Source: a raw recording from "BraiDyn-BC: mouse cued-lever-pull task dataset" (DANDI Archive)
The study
25 water-restricted, head-fixed mice were trained over 15 sessions to pull a lever with the right forelimb within 1 s of a tone and hold it for a water drop, while the dorsal cortex was imaged through the intact skull. The collection was made to relate cortex-wide activity to movement and to behavioural change during learning.

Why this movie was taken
It is one of many recordings, not chosen for what it shows: training day 12 of 15, awake female VG1-GC#52 (VGluT1-Cre::Ai162, 124 days old; GCaMP6s in excitatory neurons, population signal, not single cells). Left panel: blue-excited fluorescence, fixed contrast. Right panel: blue minus violet dF/F against each pixel's 25th percentile in the clip, -4.1% (black) to +24.4% (white), brighter = more active; some blood-flow signal can remain on vessels. Olfactory bulbs at top, visual cortex at bottom, left hemisphere on the left. 0 to 59.4 s, 199 frames, about 0.3 s each (9 raw frames averaged), so faster events are blurred. Spatial scale not recorded. Tone with successful pull 3.8 s; water 4.1 s. Further pulls, many with licks, include 8.5-10.3, 15.8-17.9, 21.2-22.2, 27.3-27.9, 42.8-43.2 and 55.3-55.7 s.

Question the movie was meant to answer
How, if at all, does activity across the dorsal cortex vary with the tone, lever pulls, licking, reward and body movement, and where?

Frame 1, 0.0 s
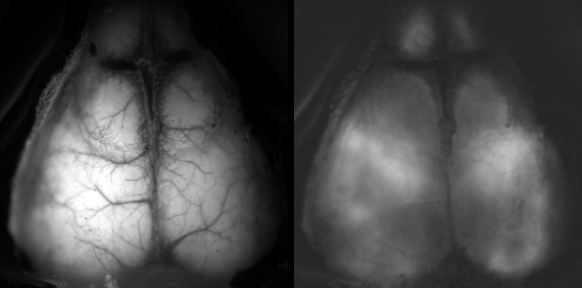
Excitatory neurons across the mouse's dorsal cortex carry GCaMP6s, which brightens as calcium enters firing cells, so each spot sums the spiking and synaptic activity of many cell bodies and their processes, weighted toward the upper layers. Through the intact skull lie the olfactory bulbs, frontal and motor cortex, the somatosensory body map behind and lateral to it, and retrosplenial and visual cortex at the back; surface vessels and the midline sinus absorb light and look dark. In other work, motor and somatosensory areas exchange signals during movement, and licking and arousal recruit much of the cortex. Here a trained, thirsty mouse pulls with the right forelimb, so left sensorimotor cortex should be driven by the limb most directly, while licking should engage both sides.

Before the tone at 3.8 s, the cortex is already active and patterned. Both hemispheres show raised activity in what is probably limb and trunk somatosensory cortex, as an oblique band on the left and a broader patch on the right. The right posterolateral cortex, probably visual, and the olfactory bulbs, more so the left, are also raised, while frontal cortex is moderate and medial posterior cortex quieter. Spontaneous movement such as posture shifts could produce this bilateral pattern, as could ongoing internally generated activity; one frame cannot separate them.

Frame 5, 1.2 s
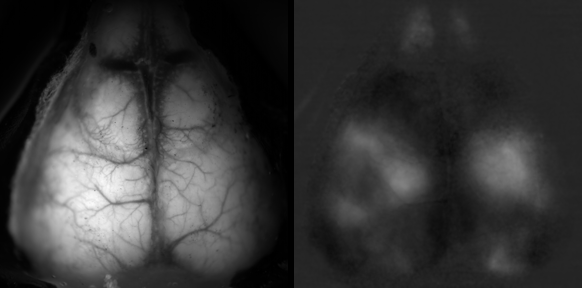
Most of the dorsal cortex quietens over this second, before any tone or recorded pull, so excitatory firing is probably falling across areas together. Lateral frontal cortex dims first, by 0.6-0.9 s, and by 1.2 s it and the medial and posterior cortex on both sides have dropped to or near their baseline. The olfactory bulbs hold until 0.9 s, then fade.

The two somatosensory patches outlast this drop and stand out as islands. On the left, the medial end of the band, probably hindlimb or trunk cortex, stays strongest while its lateral end fades. A left posterolateral spot, perhaps at the edge of barrel or visual cortex, peaks at about 0.3-0.6 s and then declines.

The islands are mostly a matter of starting level: limb and trunk cortex falls by as much as retrosplenial cortex, about 5-6 percentage points between 0.6 and 1.2 s, but from 13%. Slow GCaMP6s decay can therefore account for much of it, and the load sensor records little movement here (0.4 of the session average), so continued posture input is possible but not needed. A fall in arousal or the end of an earlier movement could explain the shared drop; residual blood-flow signal may contribute.

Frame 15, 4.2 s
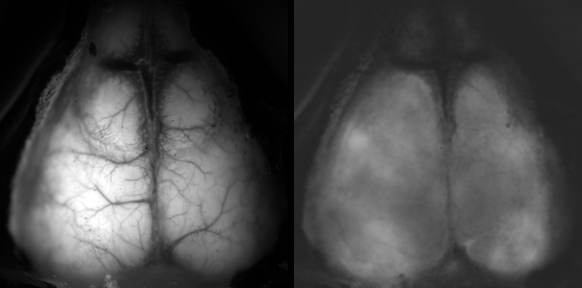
Almost the whole dorsal cortex becomes active within the 0.6 s to 4.2 s, an interval spanning the tone (3.8 s), the successful pull and water delivery (4.1 s). The first rise, at 3.9 s, is already on both sides and spans frontal, lateral and retrosplenial cortex. By 4.2 s it is strongest at a left lateral spot, probably forelimb or orofacial somatosensory cortex (about 12%, against 7% on the right), with frontal and limb cortex near 8%. Left-sided limb drive fits the spot, while the wide rise suggests arousal and movement signals reaching many areas; tone, pull and early licking cannot be separated here. The brain stays in place, and the faint glow at the tissue edge rises in proportion to the cortex, as scattered fluorescence would, so motion does not explain the step.

Before the tone, the somatosensory islands fade by about 2.1 s and their medial parts fall below baseline by 3.3 s, so whatever drove them has probably ended. Activity moves to visual cortex, first a right posterolateral spot, then a larger left region, and a strip beside the midline. This pre-tone pattern could reflect visual input, eye movement or internal activity, with little body movement recorded.

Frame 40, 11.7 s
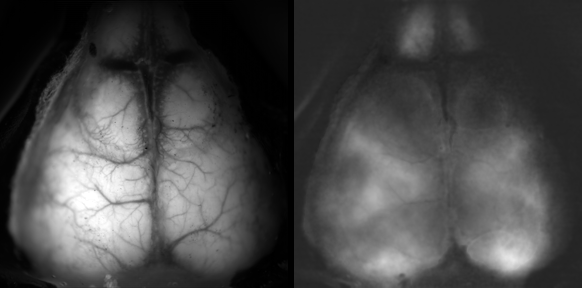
The cortex reaches its strongest sensorimotor response of the clip so far at 4.5-4.8 s, as the mouse keeps pulling (4.1-6.9 s) and licking (4.1-7.8 s). Left lateral cortex, probably forelimb or orofacial, rises to about 21%, nearly twice its right counterpart, and lateral frontal cortex reaches 14-15% on both sides. Right-forelimb drive fits this left bias, with tongue, jaw and arousal signals adding the rest.

Activity then moves backward. Both visual areas peak at 5.4-5.7 s; the brightened midline sinus is probably residual blood-flow signal. By 6.6 s right hindlimb or trunk cortex peaks near 23%, and by 7.8 s the left is as strong while visual cortex has fallen. Pulling, licking and above-average body movement all continue here, so postural pushing and limb feedback are likely drivers.

During the 8.5-10.3 s pull the limb patches stay active but below their peak, with no clear left dominance, so forelimb drive alone does not explain them.

By 11.7 s they have weakened, frontal cortex is quiet and visual cortex, rising since about 10.5 s, is strong again, most on the right. The olfactory bulbs, raised since about 5.4 s, stay active, perhaps from sniffing. Visual and somatosensory cortex peak at different times, which a single arousal signal would not produce.

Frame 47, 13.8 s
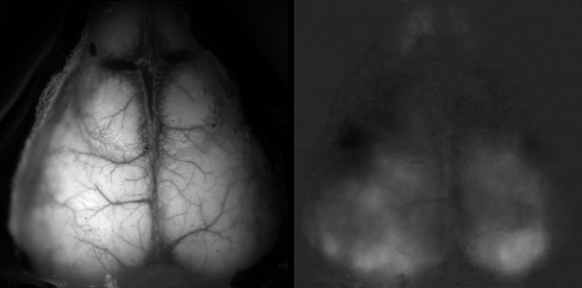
The cortex quietens from front to back once a last rise in visual cortex has passed, probably because the drive behind the preceding active state, perhaps movement or arousal, has ended. A short pull with licks (11.8-12.1 s) comes first, and it adds only about 1-2 percentage points to frontal and limb cortex on both sides. Right visual cortex, already high, climbs to a peak of about 20% at 12.3-12.6 s, with a weaker rise on the left. So large a visual response beside so small a sensorimotor one points to visual input or eye movement rather than limb feedback, perhaps prompted by the pull.

By 13.2 s activity is falling almost everywhere. Lateral frontal cortex drops below baseline by 13.5 s, and by 13.8 s the lowest point is in left lateral cortex, probably forelimb or orofacial somatosensory cortex, which was active at 11.7 s. The olfactory bulbs fade too. Medial somatosensory and especially visual cortex stay above baseline, partly through slow GCaMP6s decay from a higher peak.

This repeats the early pre-tone quietening, again with lateral frontal cortex leading. The left lateral dip could be reduced firing or delayed blood-flow signal.

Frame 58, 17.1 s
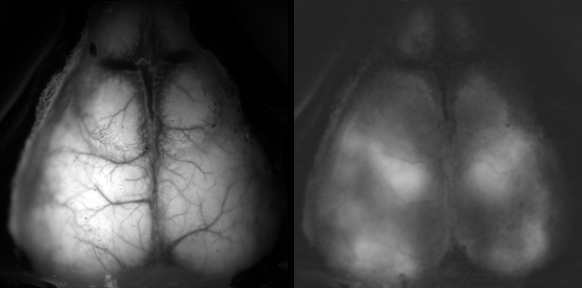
Cortical activity falls to a trough and then rebuilds around the listed pull (15.8-17.9 s), with somatosensory and frontal areas recovering before visual cortex. The quietening continues through 14.4 s, but limb and trunk cortex stays slightly raised. Between 15.0 and 15.6 s both visual areas fall well below baseline, just before the listed pull onset. The load sensor is low then (0.4), so less visual input is likelier than suppression by movement, and residual blood-flow signal may deepen the trough.

By 15.9 s frontal cortex and lateral somatosensory cortex, slightly more on the left, rise by 2-3 percentage points while visual cortex is still low, as expected if right-forelimb drive begins here. The larger rise comes at 16.5-16.8 s, with the first lick contacts (16.5-16.6 s): limb and trunk cortex climbs from about 3 to 11%, activity spreads across both hemispheres and the olfactory bulbs, and visual cortex recovers. Licking, posture and arousal thus probably add more than the pull's start. A right posterior vessel also brightens, a residual blood-flow signal.

At 17.1 s probable hindlimb and trunk cortex dominates on both sides, the left band reaching laterally toward forelimb cortex. Whole-body bracing during the pull is a likely cause, and the load sensor reads high (1.9).

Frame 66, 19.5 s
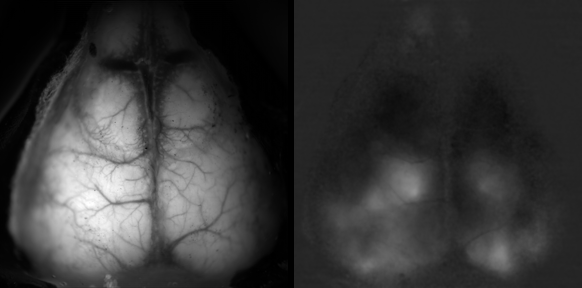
As the listed pull ends at 17.9 s, the cortex leaves its movement-related pattern, with visual areas rising before frontal and lateral areas shut down. Through 18.0 s, probable hindlimb and trunk cortex stays strong on both sides, and a separate left lateral spot, probably forelimb or orofacial cortex, remains raised at nearly twice its right counterpart. Sustained limb and body feedback fits this, though the strong right patch again argues against right-forelimb drive alone.

Visual cortex then surges at 18.3-18.6 s, most in its right lateral part (about 19%), while frontal cortex fades. Eye movement, changed visual input or release from movement-linked suppression are possible causes.

By 19.2 s frontal cortex is below baseline on both sides and lateral somatosensory cortex has dimmed, a third front-led quietening. Because the baseline is not zero firing, the speed of the drop cannot separate reduced firing and GCaMP6s decay from delayed blood flow. The left hindlimb or trunk patch outlasts its right counterpart (8 against 2% at 19.5 s). A small focus within it holds near 12% while its surroundings fade, so local input or simply a higher start could keep it up. The remaining right visual activity now lies more medially.

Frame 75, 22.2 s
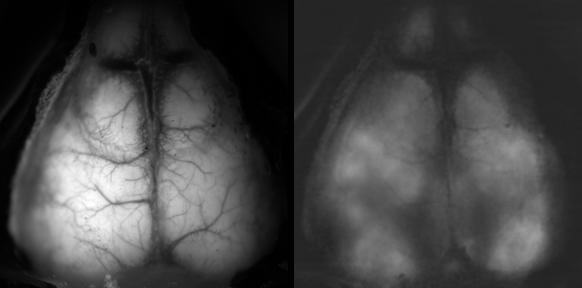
The cortex passes through another quiet phase, switches to a visual and then midline pattern, and enters a broad active state during the listed pull (21.2-22.2 s). The left hindlimb or trunk patch declines slowly, to about 5% by 20.4 s, while the right is already weak; right lateral and medial posterior cortex fall below baseline then.

At 20.7 s left visual cortex surges within one frame to about 15%, three times the right, with little activity elsewhere. One-sided visual input or an eye movement is a likely cause. By 21.0 s both visual areas share activity with paired strips beside the midline, probably retrosplenial cortex, and weaker medial frontal activity, while limb cortex is almost at baseline. In other work, these regions are linked anatomically and often co-active. The sinus stays dark between the strips, favouring a neural source. The pull follows at once, but visual cortex was low before the 15.8 s pull, so visual activity is not a consistent prelude to pulling.

At 21.3 s, frontal and lateral somatosensory cortex gain on both sides as visual cortex drops. After a weaker moment at 21.6 s, 22.2 s brings strong bilateral lateral, limb and visual activity and raised olfactory bulbs. This jump comes with the first lick contact (22.1 s) rather than the pull's start, so orofacial movement and arousal probably drive much of it.

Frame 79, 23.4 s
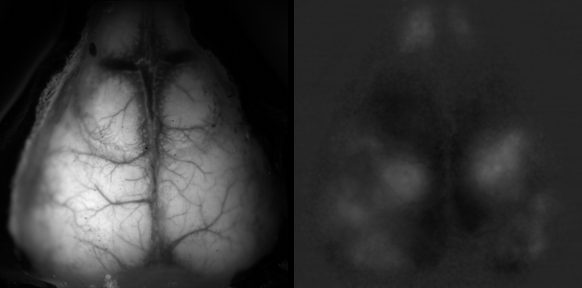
The cortex ends its broad active state just after the listed pull, and activity contracts to hindlimb or trunk somatosensory cortex. At 22.5 s these patches and both visual areas strengthen while frontal cortex stays raised. By 22.8 s the left patch remains near its peak as frontal and right visual cortex fall. Its rise after the pull's end at 22.2 s suggests feedback from posture or limb return, although slow GCaMP6s kinetics could delay the peak.

By 23.4 s frontal and medial posterior cortex are below baseline, while the patches persist, the right now slightly stronger. Right visual cortex collapses from its medial part outward, leaving a faint lateral strip, whereas the left keeps a weak signal. This is a fourth quietening with frontal cortex falling early; as after the 15.8 s pull, it probably reflects loss of movement or arousal drive, with delayed blood flow possibly deepening it.

The olfactory bulbs stay raised, unlike at 13.8 s, perhaps through continued sniffing, so their activity is partly independent of the cortical shutdown.

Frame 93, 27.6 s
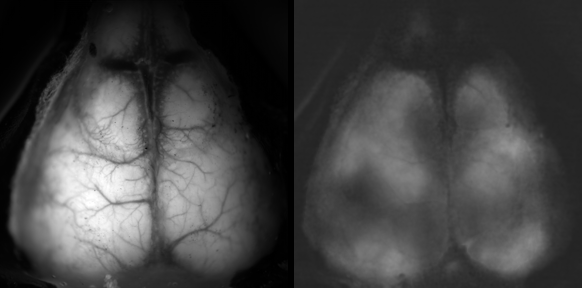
The cortex completes its shutdown, shows a strong visual surge and a midline pattern while the animal is nearly still, then enters a broad active state during the 27.3-27.9 s pull and licks. By 24.0 s most areas are below baseline, with a small right hindlimb or trunk focus outlasting the left, and retrosplenial cortex stays lowest to 24.9 s.

Visual cortex then surges on both sides, peaking at 25.2 s at about 21% on the right and 13% on the left. The load sensor reads 0.1 over 24-26 s, so body movement cannot explain it; visual input, eye movement or internal activity could. Paired probable retrosplenial strips and medial frontal cortex join it, clearest at 25.5 s, while limb and trunk cortex forms dark bands on both sides. This repeat of the 21.0 s pattern suggests a recurring internal or visual state between movements. It fades from 25.8 s, and the momentary pull at 26.2 s, without licks, brings only a small limb response (about 2% at 26.4 s). Probable barrel cortex is then low on both sides. The olfactory bulbs, low at 25.5 s, rise slightly by 26.7 s.

By 27.6 s lateral frontal, limb somatosensory and visual cortex rise on both sides, probably with movement, licking and arousal. The left lateral area, probably barrel cortex, stays comparatively low, favouring regional neural drive.

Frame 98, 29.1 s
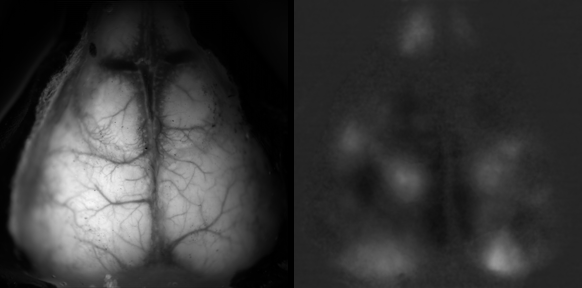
The cortex peaks in sensorimotor areas as the listed pull ends, then shuts down again from the front, leaving separate somatosensory and visual islands. At 27.9 s activity is strongest in a left band from probable forelimb or orofacial cortex to hindlimb or trunk cortex, and in a right lateral focus. Feedback from limb, face and posture would explain this bilateral map better than right-forelimb drive alone.

Visual cortex strengthens by 28.2 s, as the olfactory bulbs rise sharply, the left most. Sniffing after the pull is a likely cause, and the bulbs stay raised while the cortex falls, again showing partial independence.

Frontal cortex fades by 28.5 s and is near or below baseline by 28.8 s. By 29.1 s the left band has split into two foci, the right patch is weaker, and probable retrosplenial cortex and left barrel cortex are below baseline. Right visual activity contracts to a bright medial focus while the left dims, so local input probably persists there, perhaps visual; decay alone would not sharpen it this way.

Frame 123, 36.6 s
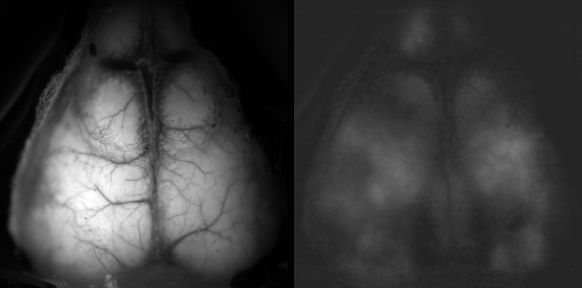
The cortex completes its shutdown, then alternates between two pull-linked somatosensory episodes and deep quiet. Right medial visual cortex first peaks alone at 29.4 s (about 12%), so local input persists there. By 30.3 s frontal and lateral cortex are below baseline on both sides, with only small paired hindlimb or trunk foci and medial visual remnants; left visual cortex flickers at 30.9 s.

A short pull with a lick contact (31.9-32.1 s) starts the first episode: limb, trunk and lateral cortex rises on both sides to 7-8% at 32.4-32.7 s, so forelimb, orofacial and posture feedback is the likely driver. It fades by 33.6 s, and around 34.2 s only probable retrosplenial strips are raised.

Almost the whole dorsal cortex then falls below baseline at 34.5-35.1 s, the deepest quiet so far, retrosplenial cortex included. The load sensor reads 0.2, so low movement and arousal are likely causes. Retrosplenial strips return at 35.4-35.7 s while both visual areas stay very low, so that state need not include visual cortex.

A momentary pull at 36.0 s, without licks, is followed at 36.3 s by similar bilateral somatosensory activity (about 7%) with weaker medial frontal cortex. The olfactory bulbs rise after both episodes, later than the cortex, perhaps because sniffing follows movement.

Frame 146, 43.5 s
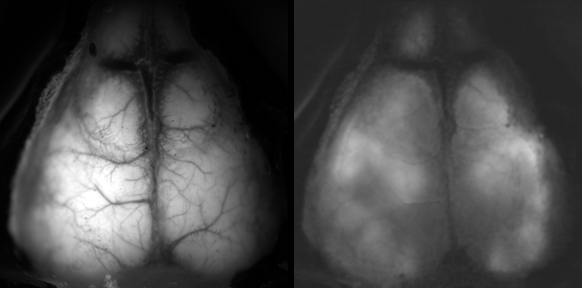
The cortex passes through several distinct states with limb cortex mostly low, interrupted by two momentary pulls without licks (39.2 and 41.4 s), then switches to a broad active state with the 42.8-43.2 s pull and lick. At 37.8 s, with no pull, medial frontal cortex and left posterolateral cortex, probably barrel or nearby visual cortex, lead, and limb cortex is weakly active.

Limb and trunk cortex falls below baseline by 39.0 s, but frontal cortex holds. The 39.2 s pull adds only a short limb rise of about 3%. At 40.2 s only lateral frontal cortex is strong, most on the left, so quietening need not start in front. This strip lies near the tongue-jaw and anterolateral motor areas that others link to licking (PMC6859494). No lick contact is recorded here, so preparation, small face movements or internal activity are likelier than licking itself.

At 41.1 s, about 0.3 s before the next pull, frontal cortex reaches 8% on both sides with retrosplenial strips around dark limb patches, while the olfactory bulbs are low. The 41.4 s pull barely lifts limb cortex (1%), so a brief pull alone is a weak stimulus. Limb patches then darken to about -4% by 42.6 s.

At 43.5 s those patches reach 12%, with lateral somatosensory cortex and the bulbs, probably through limb, face and posture feedback plus arousal.

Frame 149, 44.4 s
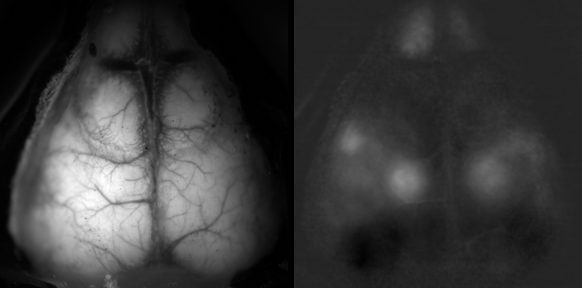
The cortex ends its broad active state within about a second, leaving a sparse somatosensory map, as the shared movement or arousal drive behind the post-pull state probably subsides; the load sensor falls from 1.1 to 0.2 across 44 s. At 43.8 s the left hindlimb or trunk patch sharpens and right lateral visual cortex stays high, while frontal cortex begins to fade. Visual and frontal areas drop together by 44.1 s. By 44.4 s frontal cortex is near baseline and visual cortex is at or below it on both sides, lowest on the left.

Paired hindlimb or trunk foci and a left lateral spot, probably forelimb or orofacial cortex, persist. The right side has only a weaker lateral arc, so lingering right-forelimb feedback could explain the spot, while posture better explains the pair; slow GCaMP6s decay from a high peak would help both.

Unlike after the 15.8 and 27.3 s pulls, visual cortex does not outlast frontal cortex. The brain does not shift, so the fall is not a motion effect; delayed blood flow may deepen the visual trough. The olfactory bulbs, highest at 44.1 s, stay active, again partly independent.

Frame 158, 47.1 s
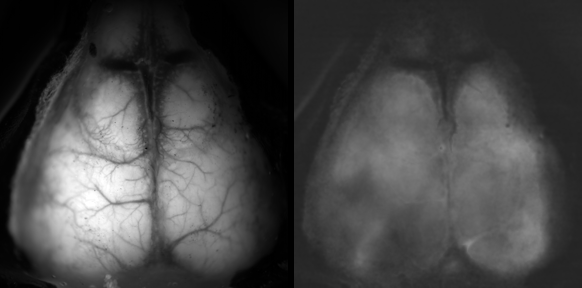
The cortex finishes shutting down, passes through the medial frontal and retrosplenial state while the animal is nearly still, then abruptly becomes broadly active with a pull (46.8-47.2 s) and licks (47.0-47.1 s). By 45.0 s nearly all areas are at or below baseline, with faint hindlimb or trunk foci that are almost gone by 45.3 s. The olfactory bulbs fade too, so they outlasted the cortex only briefly.

Medial frontal cortex restarts first at 45.6 s, with lateral visual spots on both sides. At 45.9 s the retrosplenial strips jump to about 8% within one frame, continuous with medial frontal cortex, while limb cortex stays at baseline. By 46.2-46.5 s both visual areas fall well below baseline as the midline pattern persists, so visual cortex is dispensable for this state. The load sensor reads 0.2 over 44-46 s, fitting internally generated activity at rest; its persistence up to the pull also allows a preparatory role.

At 47.1 s the limb areas fill in within one frame, in left sensorimotor, right lateral somatosensory and right visual cortex; left medial visual cortex lags. The pull, licking and arousal together are the likely drive. The bulbs barely rise yet, as usual this early, since they have lagged the cortex after earlier pulls. A bright right posterior vessel indicates a blood-flow contribution.

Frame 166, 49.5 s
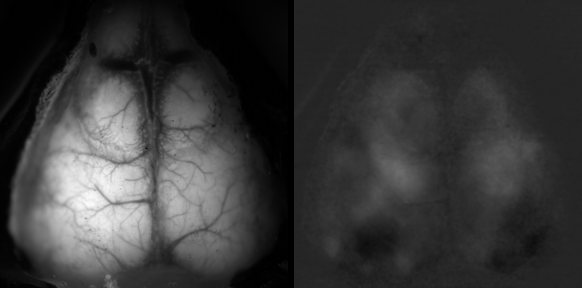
After the pull and licks that end at 47.2 s, the broad active state sharpens into a sensorimotor map, then shuts down in sequence from frontal to visual cortex. At 47.4 s a left band from probable forelimb or orofacial to hindlimb or trunk cortex and the right lateral somatosensory cortex strengthen, so limb, face and posture feedback from the pull and licking is the likely driver.

By 48.0 s both olfactory bulbs rise strongly, the left most, about 0.8 s after the pull's end and later than the cortex, perhaps because sniffing followed the movement. A left posterolateral focus, at the barrel or visual border, peaks as frontal cortex fades.

Lateral frontal cortex falls below baseline on both sides by 48.6 s, then recovers to about 3% by 49.5 s, as both visual areas fall below theirs. The load sensor reads only 0.2 over 48-50 s, so neither change follows body movement. One global loss of drive would not produce these staggered troughs; local changes in firing or delayed blood flow could. The hindlimb or trunk patches halve over about 1.5 s, as slow GCaMP6s decay would allow, so continuing posture input is not required.

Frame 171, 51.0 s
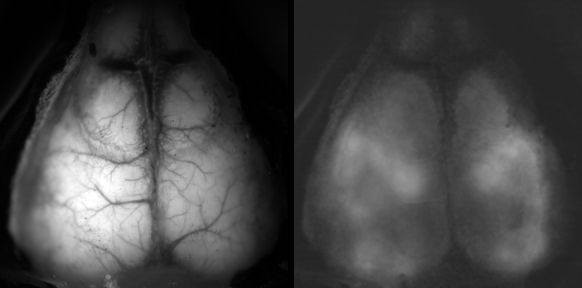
The visual cortex first falls deeper, then the two sides recover separately before a pull (50.4-50.8 s, lick at 50.6 s) brings another broad active state. By 49.8 s both visual areas reach strong troughs and probable retrosplenial cortex dips too, while the limb and trunk patches persist but fade. The right trough largely lifts by 50.1 s, but a compact left focus stays far below baseline while medial visual cortex beside it rises on both sides. Such sharp borders and unequal timing favour a local change in firing, perhaps from visual input or eye movement, and weaken delayed blood flow as the sole cause. Little body movement is recorded up to 50 s, so suppression by movement is unlikely.

Somatosensory activity is low by 50.1-50.4 s. Both hemispheres then rise at 50.7 s, during the pull and just after the lick, and by 51.0 s a left band from probable forelimb or orofacial to hindlimb or trunk cortex leads, with right somatosensory and lateral visual cortex. Limb, tongue, face and posture feedback plus arousal is the likely drive, and it again involves both sides. The olfactory bulbs follow clearly only at 51.0 s, again lagging the cortex, perhaps as sniffing begins.

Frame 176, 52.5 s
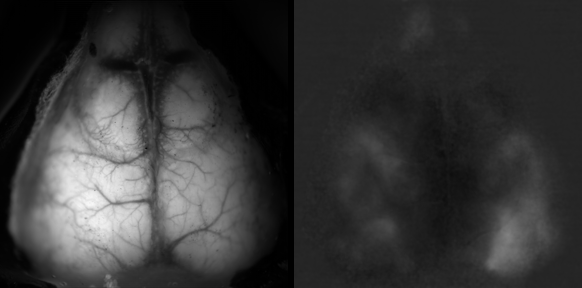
The cortex leaves its pull-related state by handing activity from sensorimotor areas to the right visual cortex, then shuts down broadly. Both limb and trunk patches remain strong at 51.3 s while the olfactory bulbs climb to a peak near 51.6 s, the left most, again lagging the cortex. Frontal cortex is already fading by 51.6 s.

At 51.9 s right visual cortex surges within one frame to about 14%, while the left gains only weakly. A momentary pull without licks is recorded at the same time, yet limb and lateral cortex keep falling, so this pull drives no visible sensorimotor response. A sharp, nearly straight medial border, probably near the edge of primary visual cortex, favours synchronous local firing over blood flow. Left-field visual input or an eye movement is a likely cause, perhaps with the pull; release from movement-linked suppression alone should be more bilateral. The resemblance to the surge after the 15.8 s pull suggests this recurs around movement.

By 52.5 s medial cortex is below baseline and the somatosensory patches are faint, as recorded movement falls; delayed blood flow may deepen this. Right visual cortex and a small left posterolateral focus outlast it, partly through slow GCaMP6s decay.

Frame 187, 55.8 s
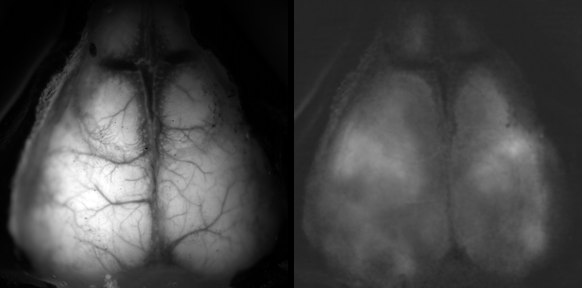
The cortex completes its deep shutdown, passes through a frontal and midline state, then switches to limb somatosensory activity with the listed pull (55.3-55.7 s) and its lick (55.6 s). By 53.7 s limb, trunk and lateral cortex fall far below baseline, most widely on the left, and visual cortex drops too, while left anterolateral frontal cortex stays slightly raised; little movement is recorded (0.3 over 52-54 s). Retrosplenial strips strengthen by 54.0-54.3 s.

At 54.6 s, about 0.7 s before the pull, lateral frontal cortex jumps to 8-11% on both sides, most on the left, yet hindlimb and trunk cortex stays near baseline. No lick contact is recorded until 55.6 s, so motor preparation, a small unrecorded face movement or arousal is likelier than licking. It has largely faded by 55.2 s, so it is not a steady ramp into the pull. Left lateral and medial posterior activity persists then.

By 55.8 s a left band from probable forelimb or orofacial to trunk cortex and a right lateral focus lead, as expected from limb, face and posture feedback. The olfactory bulbs, low at 53.7-54.6 s, recover, probably with sniffing.

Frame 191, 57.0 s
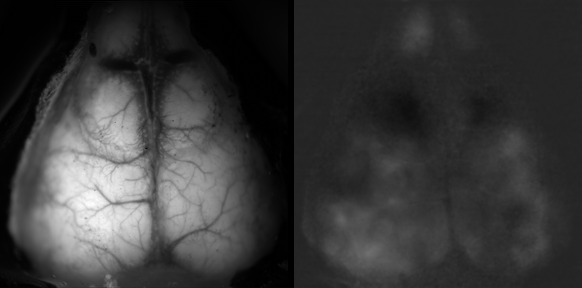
The cortex carries its limb response past the end of the listed pull (55.7 s), then shuts down from motor and frontal cortex backward. By 56.1 s activity in the left band has shifted medially to a strong focus in probable hindlimb or trunk cortex, which holds through 56.4 s alongside weaker right somatosensory activity. Postural or limb-return feedback probably drives it, with slow GCaMP6s kinetics delaying the peak.

Visual and posterolateral cortex rise on both sides at 56.4 s as frontal cortex fades. The olfactory bulbs peak around 56.4-56.7 s, the left most, and outlast much of the cortex, again suggesting sniffing after movement.

Left frontal cortex falls below baseline by 56.7 s. By 57.0 s paired troughs lie just in front of limb cortex, probably in motor cortex, deeper on the left. Reduced firing after right-forelimb use fits this asymmetry, but delayed blood flow could too. The remaining posterior activity now favours the left, so the right-dominated visual surge after the 15.8 s pull is not a fixed sequel to pulling.

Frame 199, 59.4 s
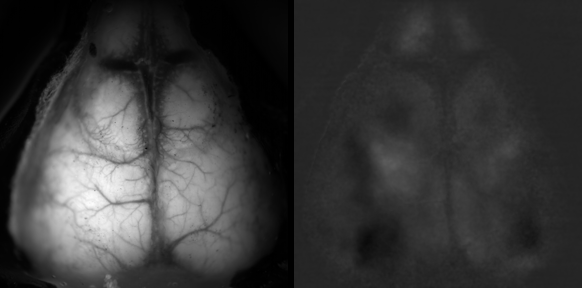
The cortex finishes its post-pull shutdown with the two visual areas in opposite states, then passes through one more brief active state, this time with no pull or lick recorded. By 57.3 s motor, limb and lateral cortex fall widely. By 57.9 s right visual cortex is well below baseline while the left stays raised, with a medial edge, mirroring the earlier right-sided surge, so side-specific visual input or eye movement is likely.

Frontal and lateral cortex recover by 58.5 s while the olfactory bulbs stay low. At 58.8 s almost the whole dorsal cortex rises on both sides, to about 4-8%, and by 59.1 s it sharpens into limb and trunk cortex, strongest on the left, as the bulbs rise. Limb or posture movement that did not pull the lever, with arousal and sniffing, could explain this. It is about half the size of the response to the preceding pull, and it shows that such a state does not need the lever.

By 59.4 s the limb patches persist as compact troughs appear in both visual areas, deeper on the left. As at 49.8 s, such local, rapid falls suggest reduced visual firing, perhaps from changed visual input, with blood flow possibly contributing.

